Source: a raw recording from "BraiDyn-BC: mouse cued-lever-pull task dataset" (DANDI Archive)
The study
Water-restricted, head-fixed mice learned over 15 sessions to pull a lever with the right forelimb after a tone for water, while the dorsal cortex was imaged. The collection was made to relate cortex-wide activity to movement and to behavioural change during learning; the mice were also imaged at rest and under anaesthesia with sensory stimulation.

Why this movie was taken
It is an awake resting-state recording after training day 15, with the animal satiated, no tones or rewards, and the lever free to pull. Female VGluT1-Cre::Ai162 mouse VG1-GC#54, 129 days old; GCaMP6s in excitatory neurons reports population calcium, not single cells, through the intact skull. Olfactory bulbs at top, visual cortex at bottom, left hemisphere on the left. Left panel: blue-excited fluorescence, fixed contrast. Right panel: blue minus violet dF/F (reduces blood-flow signals; some remain on vessels), relative to each pixel's 25th percentile in this clip, -4.0% (black) to +32.8% (white). The clip covers 0-59.4 s in 199 frames, each averaging 9 raw frames (about 0.3 s). Scale not recorded. Lever pulls: 0.2, 40.5-41.1, 41.6-41.9, 42.2, 43.1, 43.5, 57.8 s; no licks detected. Load-sensor body movement (2 s means, session average 1) is highest at 40-44 s (2.8, 3.8), with 2.0 at 28-30 s and 1.8 at 0-2 s.

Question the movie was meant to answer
How does activity across the dorsal cortex vary over time and between regions in an awake mouse without a task, and does it relate to spontaneous movement or lever pulls?

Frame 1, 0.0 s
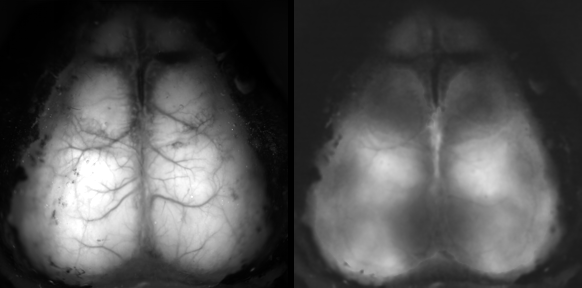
Excitatory neurons across both cerebral hemispheres carry GCaMP6s here, so each cortical patch reports the summed calcium of many cell bodies, dendrites and axons. From front to back, the olfactory bulbs lead to frontal motor cortex, then somatosensory cortex, with visual cortex at the back and retrosplenial cortex along the posterior midline. Thalamic input, long-range cortical connections and arousal-related neuromodulators normally shape this activity, and callosal fibres help match the hemispheres. With the mouse satiated and no tones or rewards, the recording asks how much of the activity arises spontaneously and how much accompanies movement.

The cortex is already active in a regional, roughly mirror-symmetric pattern. Calcium is highest in paired parietal patches, probably limb and trunk somatosensory cortex, and is also raised in posterolateral, probably visual, cortex, especially on the left. Frontal motor and retrosplenial cortex stay comparatively low. A lever pull at 0.2 s and above-average body movement fit sensory feedback or movement-related drive. However, GCaMP6s rises and decays slowly, so much of this signal probably began before the clip, and the activation on both sides argues against right-forelimb feedback alone. The bright midline strip follows the sagittal sinus and is probably residual blood signal.

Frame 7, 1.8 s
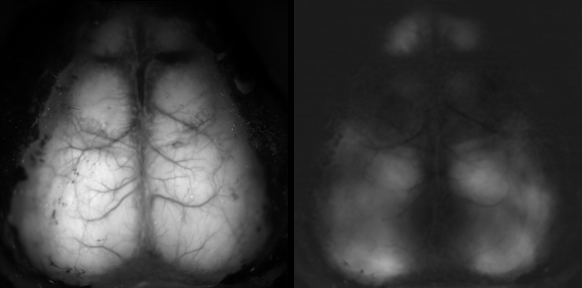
The cortex is coming down from a widespread, bilateral bout of excitation. Calcium stays high through 0.3 s, just after the lever pull, then falls in both hemispheres, most steeply after 0.9 s. Frontal and anterior lateral cortex nears baseline first, while the paired parietal patches and posterior visual cortex keep more signal. Reduced firing, followed by calcium clearance and slow GCaMP6s decay, probably explains the fade. The lingering regions started higher, and the blood correction also props them up: raw parietal fluorescence is already back at baseline at 1.8 s, when the corrected signal is still about 10% above it. Ending movement could contribute, but a 2 s movement average cannot establish that.

The olfactory bulbs follow a different course: their calcium rises to about 1.2-1.5 s as the cortex falls, then eases. Mitral and tufted cells are the likely source, perhaps driven by sniffing, though breathing was not measured here.

The sinus signal halves between 0.3 and 0.6 s and then fades. The brain shifts sideways too little to produce it, so altered sinus blood filling around the movement, or slight out-of-plane motion, is likelier.

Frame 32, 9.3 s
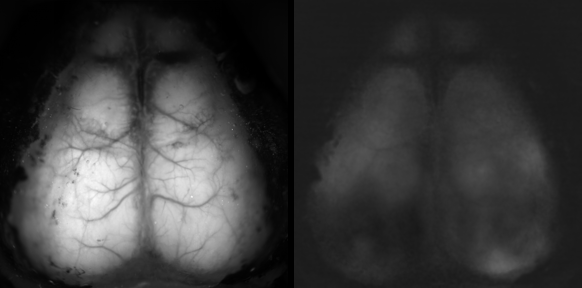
The cortex lets its opening bout die away region by region, adds a late visual burst, then begins a weaker and differently organised bout, with no lever pull. The paired parietal patches hold corrected signal to about 3 s, though much of that persistence comes from the blood correction, and fade slowly to about 6 s. Visual cortex outlasts them: its left side brightens at 4.2 s and more strongly at 6.0 s, to about 19%, with the lateral right side joining at about 14%. Fresh firing, not just slow GCaMP6s decay, must sustain it, perhaps from visual thalamus or local recurrent circuits. Brief paired lateral and frontal spots at 4.8 s suggest whisker areas also fire. By 7.2 s visual and retrosplenial cortex have dropped below baseline.

Anterior lateral cortex dips below baseline on both sides at 3.0 s. Raw fluorescence dips there too with little sign of extra local blood, so a pause in firing after the bout is the likelier reading.

Small bilateral parietal patches stand out again from 7.8 s and lateral foci follow at 9.0 s. By 9.3 s weak calcium spreads through frontal and lateral cortex, with a focus in right posterior visual cortex and little on the left. A shared arousal-related drive could explain the breadth, but the one-sided focus suggests additional local input.

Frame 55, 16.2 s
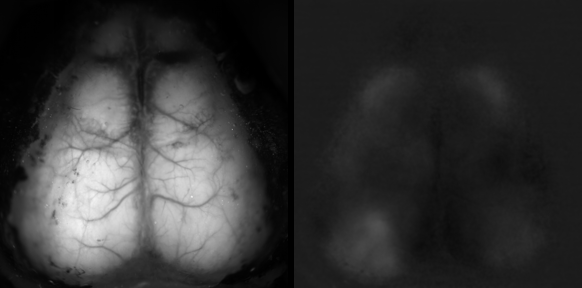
The cortex moves through a series of brief regional states without any lever pull. The weak, widespread activity at 9.3 s collapses in frontal and lateral cortex by 10.5 s. Visual and retrosplenial cortex then fire in a sharp bilateral volley at 11.1 s: left visual cortex, already raised at 10.8 s, reaches about 20% and the right about 13% in one step, while frontal cortex stays silent. The volley halves within 0.3 s, leaving weak posterior activity at 11.7 s with the parietal patches below baseline. The pattern then reverses: visual cortex sinks to its floor from 13.5 to 14.4 s while anterolateral frontal cortex fires in two pulses, at 13.5 and 14.4 s, up to about 11% and nearly equal in the two hemispheres. Medial and right posterolateral cortex join a broad rise at 15.0 s, leaving the frontal pair and left visual cortex at 16.2 s.

The mirror symmetry suggests coordination by callosal and thalamocortical loops, with arousal probably biasing which network is active. Visual cortex, however, favours the right at 9.3 s and the left at 11.1 and 16.2 s, so each hemisphere also receives independent drive.

The visual dip comes 2-3 s after the volley, when the inferred blood signal has returned to its earlier level, so reduced firing explains it better than delayed blood inflow. Whether inhibition or lost drive causes it is not shown.

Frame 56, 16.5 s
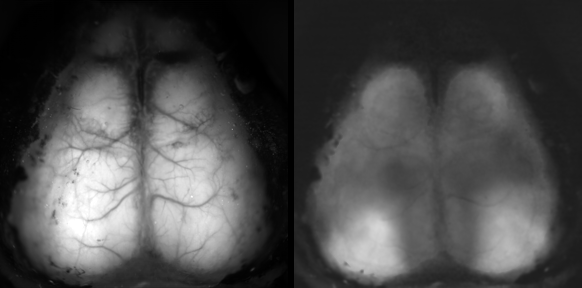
Excitatory neurons across nearly the whole dorsal cortex fire together within about 0.3 s, turning the weak left-sided visual activity of 16.2 s into a strong bilateral event. Calcium rises most in the visual cortex of both hemispheres, with left still ahead of right, and moderately in frontal motor, lateral and retrosplenial cortex. The paired parietal patches that dominated the opening bout now rise least, so this bout recruits a different network.

The olfactory bulbs barely change, which argues against a brightening of the excitation light. Blood flow normally responds too slowly to explain this jump, although thin vessel traces remain.

A shared thalamocortical or arousal-related volley probably reaches both hemispheres, with visual cortex already primed or receiving extra drive. The left-sided lead would also allow spread from there through callosal fibres, but 0.3 s sampling cannot separate these routes. No lever pull accompanies the event; a visual stimulus, eye movement or small body movement remains possible.

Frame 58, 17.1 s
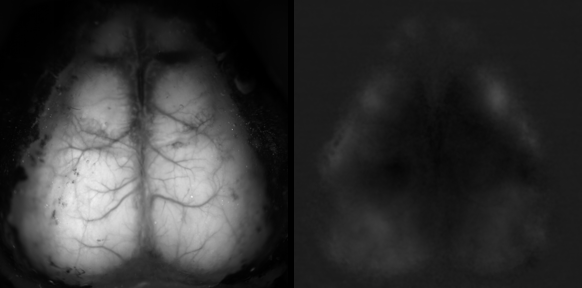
The cortex-wide volley ends almost as abruptly as it began. Visual cortex on both sides loses about half its calcium signal by 16.8 s and is only just above baseline at 17.1 s, while medial frontal, parietal and retrosplenial cortex fall below baseline, lowest in the left parietal patch. A brief synchronous burst followed by shared reduced firing, from recurrent inhibition or loss of thalamic drive, probably explains this. The fall is quick for GCaMP6s, however, so blood inflow after the burst, incompletely corrected, may be deepening it.

Anterolateral cortex holds its calcium longest, with the right focus clearest, so these neurons probably keep firing. This pair was active at 13.8 and 16.2 s and may include orofacial sensorimotor areas, although no licks were detected.

The olfactory bulbs rise briefly at 16.8 s as the cortex falls, repeating the order after the opening bout. A sniff during a brief arousal could link them, but remains a guess.

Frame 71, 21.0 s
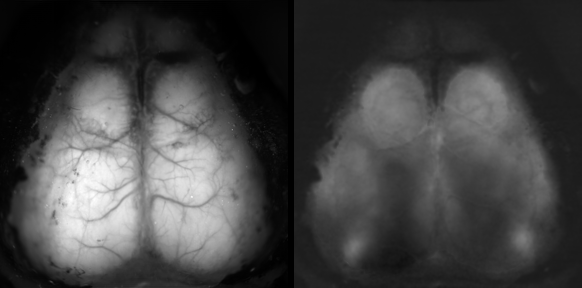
The cortex hands activity from a frontal network to a midline-posterior one, falls nearly silent, then fires broadly again, without a lever pull. The anterolateral pair strengthens and spreads into frontal cortex by 17.7 s, so new firing, not slow GCaMP6s decay, sustains it, while visual cortex drops below baseline. Frontal activity comes in pulses, peaking near 18.3 and 19.2 s, probably through frontal-thalamic loops. Retrosplenial cortex joins at 18.3 s and, with visual cortex, outlasts the frontal pair at 19.8 s. By 20.4 s frontal and lateral cortex are below baseline.

Between 20.7 and 21.0 s calcium jumps across both hemispheres, strongest in frontal cortex (from below baseline to 10-14%) and paired posterolateral visual foci; parietal and medial visual cortex stay low. Unlike the volleys at 11.1 and 16.5 s, this event favours frontal cortex, so a shared arousal drive probably recruits different networks each time. The foci may lie near the lateral V1 border, where callosal fibres are dense in rodents (PMC4144898). The load sensor is mildly raised at 20-22 s (0.9) and the sinus brightens, so a small movement may accompany the event; the tiny brain shift sharpens frontal rims but is far too small to create the frontal rise.

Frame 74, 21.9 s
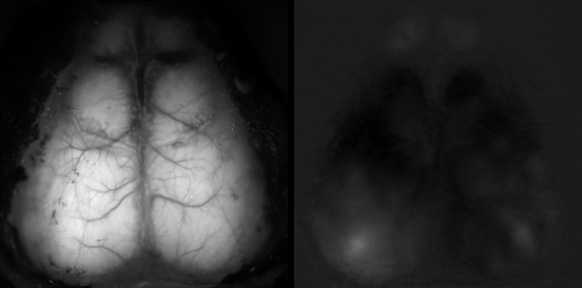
The broad bout shuts down within 0.6 s, but visual cortex escapes the shared fall. Frontal calcium roughly halves by 21.3 s and is near baseline at 21.6 s. By 21.9 s frontal tips and anterolateral cortex lie below it, with lateral cortex deeper on the left, whereas this anterolateral territory outlasted the 16.5 s volley. Shared withdrawal of drive or recurrent inhibition probably contributes, since the fall is fast for GCaMP6s. The raw fluorescence dips about as much as the corrected signal, so delayed blood inflow adds little here.

The paired posterolateral visual foci dim to 21.6 s, then diverge: the left brightens and spreads while the right keeps fading. New local firing, not indicator decay, must sustain the left, so callosal coupling does not lock the pair.

The olfactory bulbs, already slightly raised at 21.0 s, peak at 21.3 to 21.6 s and ease, again a little behind the cortex. This fits a linked arousal-sniffing response, though the rise is only about 3% and sniffing remains unmeasured.

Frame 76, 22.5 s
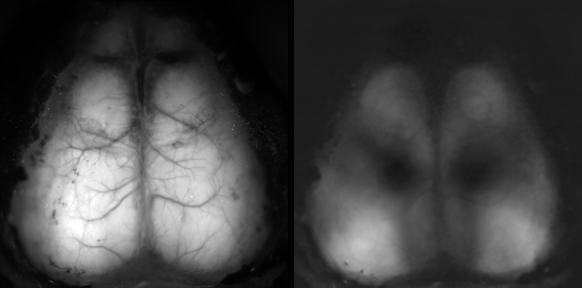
Excitatory neurons across both hemispheres fire in another visual-dominated volley, close in layout to the one at 16.5 s. At 22.2 s most of the cortex sinks further below baseline and the right visual focus disappears, while left visual activity spreads medially. Within the next 0.3 s visual cortex rises strongly on both sides, to about 20% on the left and 14% on the right, while frontal and retrosplenial cortex rise moderately. The paired parietal patches only climb back to baseline.

This repeat suggests a recurring network state rather than random recruitment. Left visual activity precedes this volley as it did those at 11.1 and 16.5 s, which fits local priming or spread through callosal fibres, but right visual cortex goes from below baseline to about three quarters of the left in one step, so a shared thalamocortical or arousal-related drive is probably also needed. The straight medial edges of the visual patches may mark the border with retrosplenial cortex.

The olfactory bulbs do not brighten with the cortex, arguing against an illumination change. No lever pull occurs; an eye or small body movement remains possible.

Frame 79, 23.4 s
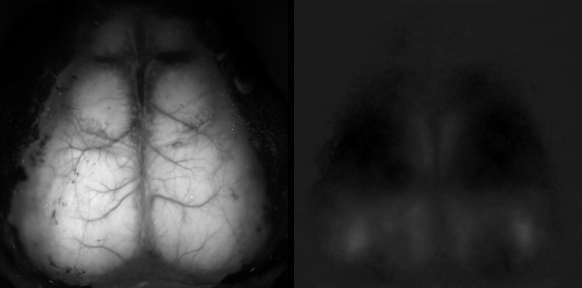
This visual-dominated volley lasts slightly longer than its predecessors, then collapses from the outside in. Visual cortex is only modestly dimmer at 22.8 s, whereas it had halved within 0.3 s after 11.1 and 16.5 s. By 23.1 s frontal and lateral calcium falls steeply, while medial frontal and retrosplenial neurons hold theirs. At 23.4 s anterolateral and parietal cortex lie below baseline on both sides, leaving weak midline strips and the paired posterolateral visual foci seen at 21.0 s.

Anterolateral cortex outlasted the 16.5 s volley but is among the first to drop here, so similar bursts can hand over to different networks. Shared loss of thalamic drive or recurrent inhibition probably ends the burst; the dips show little sign of extra blood. Both visual foci now persist together, perhaps through continued callosal or thalamic input, although slow indicator decay could contribute.

The olfactory bulbs stay slightly below baseline throughout, so no cortical-bout-then-sniff sequence occurs here.

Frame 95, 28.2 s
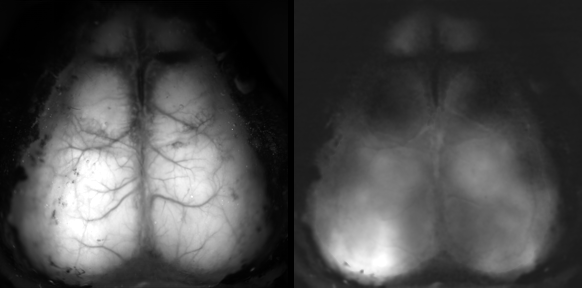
The cortex passes through weak, brief regional states, then enters a bout that already matches the opening one and exceeds it in visual cortex, probably linked to body movement. At 24.0 s the posterolateral visual foci brighten once more together with paired lateral foci and a medial frontal pair, then fade by 24.9 s. At 25.8 s the lateral foci return with weak frontal spots. These pairs may be whisker somatosensory and motor cortex coupled through their reciprocal connections. They fall quiet by 26.7 s. Left visual cortex fires alone at 27.3 s while right lateral cortex lies below baseline.

From 27.6 s calcium surges, and by 28.2 s it is high in left visual cortex (about 27%) and both parietal patches, and raised in right visual cortex and the olfactory bulbs; anterolateral frontal cortex stays low. Above-average movement at 28-30 s, without a lever pull, and this return of the opening bout's parietal pattern suggest a movement-associated network driven by arousal and somatosensory feedback. The sparing of frontal cortex argues against an illumination change, and the brain shifts too little to matter. Left visual cortex leads as it did at 11.1, 16.5 and 22.5 s, so local priming or visual input probably adds to the shared drive.

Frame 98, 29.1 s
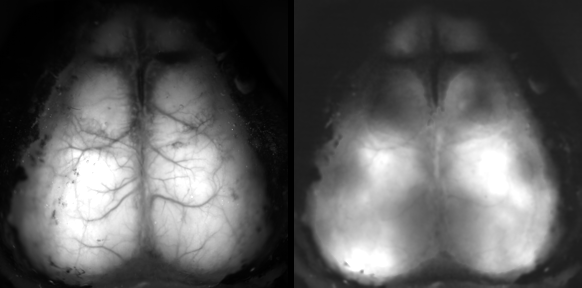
The movement-associated bout builds into sustained firing whose centre moves from left visual cortex to the paired parietal patches. Parietal calcium climbs at every step from 27.6 to 29.1 s, unlike the 0.3 s jumps of the earlier volleys, so continuing input, with slow GCaMP6s adding up successive firing, probably drives it. The right patch leads and reaches the display ceiling, then the left brightens in a smaller core; raw fluorescence shows the right lead too, while part of the left's late growth comes from the blood correction. Left visual cortex levels off by 28.8 s and eases slightly, while right visual cortex catches up.

Limb and trunk feedback from a postural or stepping movement fits this pattern, perhaps stronger from the left body because the right hemisphere dominates; limb movement is not shown. Territory lateral to each patch, perhaps whisker or face cortex, stays much dimmer, as does retrosplenial cortex, so arousal alone cannot explain the layout. Frontal cortex joins weakly, more on the right, medially and anterolaterally. The sinus brightens alongside, as at 0 and 21.0 s, but the brain hardly shifts, so displacement explains little of the rise.

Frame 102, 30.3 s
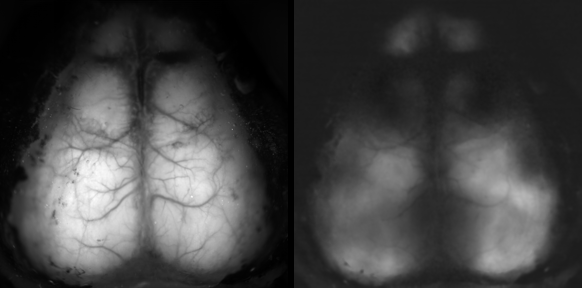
The movement-associated bout winds down over about 1.2 s, probably as somatosensory feedback and arousal drive ease. Calcium falls step by step in both hemispheres, near what slow GCaMP6s decay would give after firing drops. Blood inflow complicates the rate: the raw parietal fluorescence falls faster, from about 17-25% at 29.4 s to 6-8% at 30.3 s, while the corrected signal is still 14-17%, so the correction may prolong the apparent fade. The right parietal core largely leaves the display ceiling after 29.4 s, so its true peak is hidden.

The regions do not fade equally. Anterolateral frontal cortex slips to near baseline and retrosplenial cortex follows, while parietal and visual cortex keep signal, the same order as after the opening bout. Left visual cortex, which led the rise, dims more than the right. A right-sided band between the parietal patch and visual cortex, perhaps posterior whisker or parietal association cortex, stays brightest, so input there probably lasts longer.

The olfactory bulbs hold or slightly increase their calcium to 29.7 s as the cortex fades. That fits sniffing outlasting the bout, and argues against dimmer excitation light.

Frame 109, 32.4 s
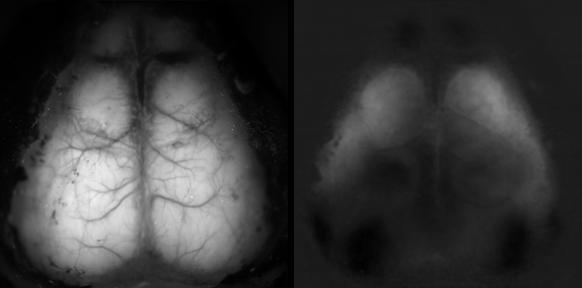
The cortex finishes its movement-associated bout, then switches to a visual-frontal network that hands activity forward, with no lever pull. Through 31.2 s visual calcium drains first, while both parietal patches and the right posterolateral band fade more slowly, consistent with lingering somatosensory input, slow indicator decay or a blood-correction remnant.

From 31.5 s visual and anterolateral frontal neurons fire together in both hemispheres, leaving the parietal patches dim. Visual cortex then fades by 32.1 s, and its posterolateral parts fall below baseline at 32.4 s, along with the left parietal core. Anterolateral calcium instead persists and spreads into medial frontal cortex and back along the lateral margin, so firing there probably continues, perhaps through frontal-thalamic loops.

This visual-to-frontal order repeats that of 16.5-17.7 s, but the volleys at 11.1 and 22.5 s had no such prompt successor, so it is one route among several rather than a fixed sequence. Reduced drive or recurrent inhibition could silence visual cortex, though delayed blood inflow may deepen the dips. The olfactory bulbs fade and dip below baseline, so no bulb rise follows this bout.

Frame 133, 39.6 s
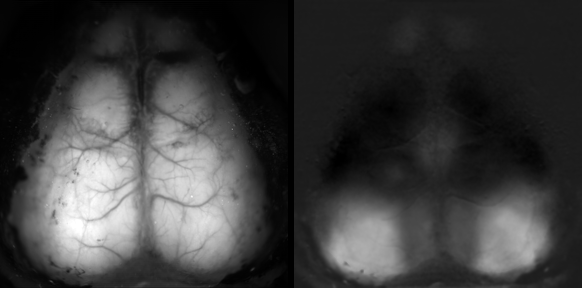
The cortex alternates between visual and frontal-lateral networks, then commits to its most visually selective state so far, shortly before the lever pull at 40.5 s. The frontal-lateral bout does not simply persist but surges at 33.0-33.3 s, reaching 14-17% in anterolateral and 12-14% in lateral cortex on both sides while visual cortex sits far below baseline; mild movement at 32-34 s (1.0) may accompany it. Visual cortex fires on both sides at 34.8 s, frontal cortex joins at 35.1 s, and by 36.0 s only anterolateral strips stay active, pulsing at 36.3 s. Left visual cortex then dips deeper than the right with no sign of extra blood.

Paired lateral foci, probably whisker cortex, return at 38.1 s with medial frontal and retrosplenial activity and fade by 38.7 s. By 39.3 s frontal and lateral cortex lie well below baseline. At 39.6 s both visual cortices leap from below baseline to about 18% in one step, without the left lead of earlier volleys, and retrosplenial cortex rises moderately, while frontal cortex stays low. The 16.5 and 22.5 s volleys raised frontal cortex too, whereas the 11.1 s one did not, so shared visual input or a pre-movement state change may drive this type. The slightly raised olfactory bulbs argue against dimmer illumination.

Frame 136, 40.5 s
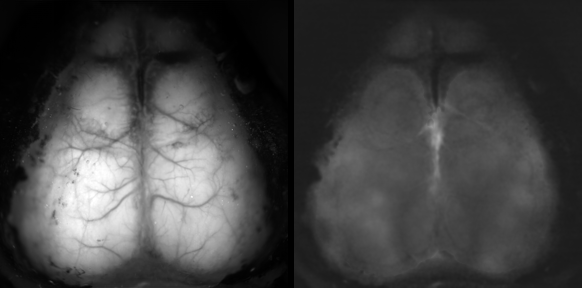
The cortex abandons its visual state before the lever pull, then switches on broadly as the pull begins. Visual calcium falls to just over half by 39.9 s and to a third, about 6%, on both sides at 40.2 s, while lateral and frontal cortex recover toward baseline. Retrosplenial neurons stay moderately active along the midline, and the parietal patches sit at baseline, so no parietal build-up precedes this pull.

Within the next 0.3 s calcium rises in lateral, parietal and frontal cortex of both hemispheres, most in left lateral, probably whisker or face, cortex; visual and retrosplenial cortex, still raised, gain almost nothing. Arousal and whole-body movement probably drive this, since no focus yet marks left forelimb cortex, opposite the pulling limb. Onset and pull share one sample, so command and feedback cannot be separated. The sinus brightens far more than cortex and the bulbs rise too. The brain shifts too little within the plane to explain either, so altered sinus blood filling or out-of-plane motion probably accompanies the effort, and the bulb rise may reflect sniffing.

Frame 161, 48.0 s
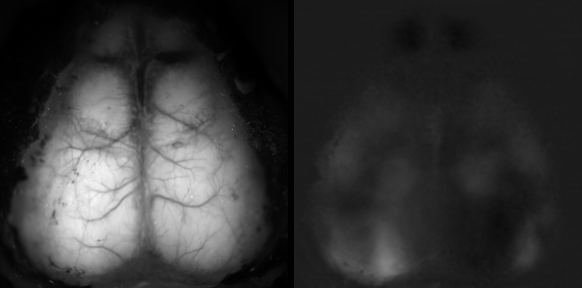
The cortex sustains its longest movement-associated bout, about 4 s, during the cluster of lever pulls and highest body movement, although its parietal peak (about 22%) stays below those at 0 and 29 s. By 41.1 s the even rise gives way to lateral cortex, paired parietal patches and posteromedial visual foci; by 42.9 s the patches and bands behind them dominate. Frontal motor and retrosplenial cortex stay dimmer. This layout supports a recurring movement network driven by somatosensory feedback and arousal. The parietal patches soon match, but the left lateral cortex and the left band behind the patch stay about 1.5 times as bright as the right during the pulls, and the 29 s bout favoured the right instead. Right-forelimb drive could contribute to this contralateral bias on top of whole-body movement, but one cluster cannot prove it. The sinus dims as the patches grow.

At 44.4 s, after the last pull, the patches and posterolateral bands outlast visual activity. By 45.6 s most cortex is quiet, left visual cortex lowest. Raw fluorescence dips there too, without extra blood, so lost drive is the likelier cause.

Weaker parietal firing returns at 46.2-46.5 s (about 9%) without a pull, when movement is slightly above average at 46-48 s, then fades, leaving left visual cortex leading at 47.4 s. The bulbs brighten alongside the main bout, peaking near 43.5 s, then sink below baseline by 48.0 s, consistent with sniffing during movement.

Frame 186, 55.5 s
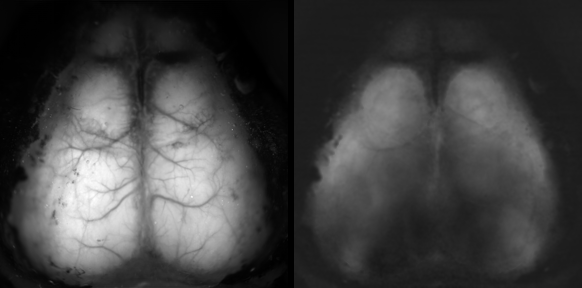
The cortex alternates between frontal-lateral and visual networks without a lever pull, and its largest event is a strong bilateral visual volley. A frontal-lateral burst comes first, at 48.3 s (about 10-12%). Visual activity then moves from the left medial focus to the right posterolateral area by 49.2 s, where it holds near 15% until 50.4 s, so local drive again differs between hemispheres. Weak parietal activity, stronger on the left, joins by 50.1 s while movement is low, so mild parietal firing does not require a listed movement peak, though small postural shifts could be missed.

At 50.7 s visual cortex of both hemispheres jumps to about 23%, nearly 30% at the right lateral focus, with retrosplenial cortex moderately raised and frontal cortex little changed. The layout resembles 39.6 s, but here right lateral visual cortex was active beforehand, so the left lead is not a rule. The volley drains by 51.6 s.

Frontal and anterolateral neurons rise on both sides at 52.8 s, after the bulbs brighten at 52.5 s, and visual cortex dips by 53.4 s. They fall by 54.3 s, then rise more strongly at 55.5 s, with lateral cortex, probably whisker or face areas, joining and medial visual and retrosplenial cortex low. Arousal acting through frontal-thalamic loops, or orofacial movement, probably drives this; brain shift is too small to explain it.

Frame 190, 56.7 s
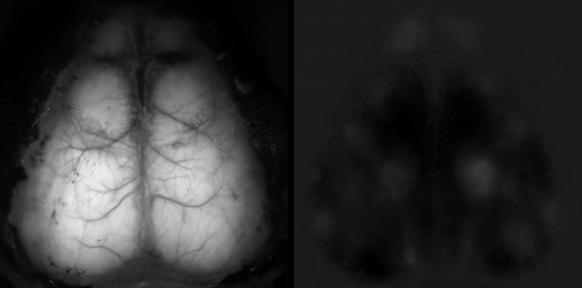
The cortex hands its frontal-lateral bout backward to somatosensory cortex, then falls quiet around a few persisting foci. By 55.8 s frontal calcium drops by almost half while both parietal territories and the posterolateral visual areas rise slightly, so new firing there extends the bout, the reverse of the visual-to-frontal order seen at 16.5 and 31.5 s. The sinus signal halves in the same step, but the brain barely shifts, so the frontal fall is probably real.

Frontal cortex nears baseline at 56.1 s and lies well below it medially by 56.7 s. Raw fluorescence dips equally there, so lost drive or recurrent inhibition explains it better than delayed blood inflow. The right parietal patch fades much more slowly than its surroundings, while the left leaves a faint remnant. Continuing limb or trunk feedback, perhaps stronger from the left body, could sustain it, though no pull or listed movement peak accompanies it.

The olfactory bulbs rise at 55.8 s and peak near 56.1 s as the cortex falls, at about the same height as at 52.5 s although the cortical bout is stronger, so bulb and frontal drive are not tightly scaled.

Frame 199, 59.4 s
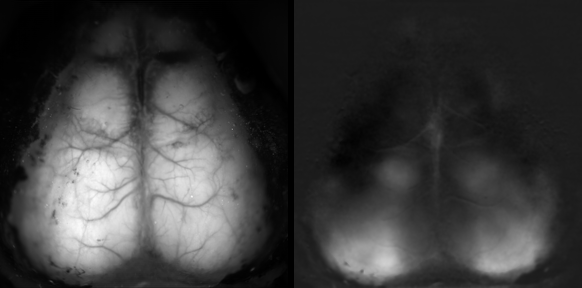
The cortex passes activity from front to back around the last lever pull, at 57.8 s, ending in a strong visual state. At 57.0 s frontal and lateral cortex lie below baseline while both parietal patches persist. By 57.6 s anterolateral frontal cortex fires strongly on both sides, with left visual cortex suppressed. This could be motor preparation, but the pull may fall within that same sample.

At 57.9 s both parietal patches jump to about 10% while frontal calcium still lingers, fitting limb feedback; frontal calcium is largely gone by 58.2 s as the bulbs rise, perhaps with sniffing. The patches hold a plateau to 58.8 s, nearly equal on the two sides, so they give no clear right-forelimb signature. Visual cortex then climbs to about 17% by 59.1-59.4 s while left anterolateral and lateral cortex sinks below baseline, the right staying near it, and the bulbs return to baseline. Stepwise growth suggests sustained firing, perhaps from visual input or post-movement arousal. Persistent sinus signal suggests a changed blood filling accompanies it.

Unlike the broad rise at 40.5 s, this pull brings a sequence, so pulls have no single cortical signature, and large regional states also occur without them.

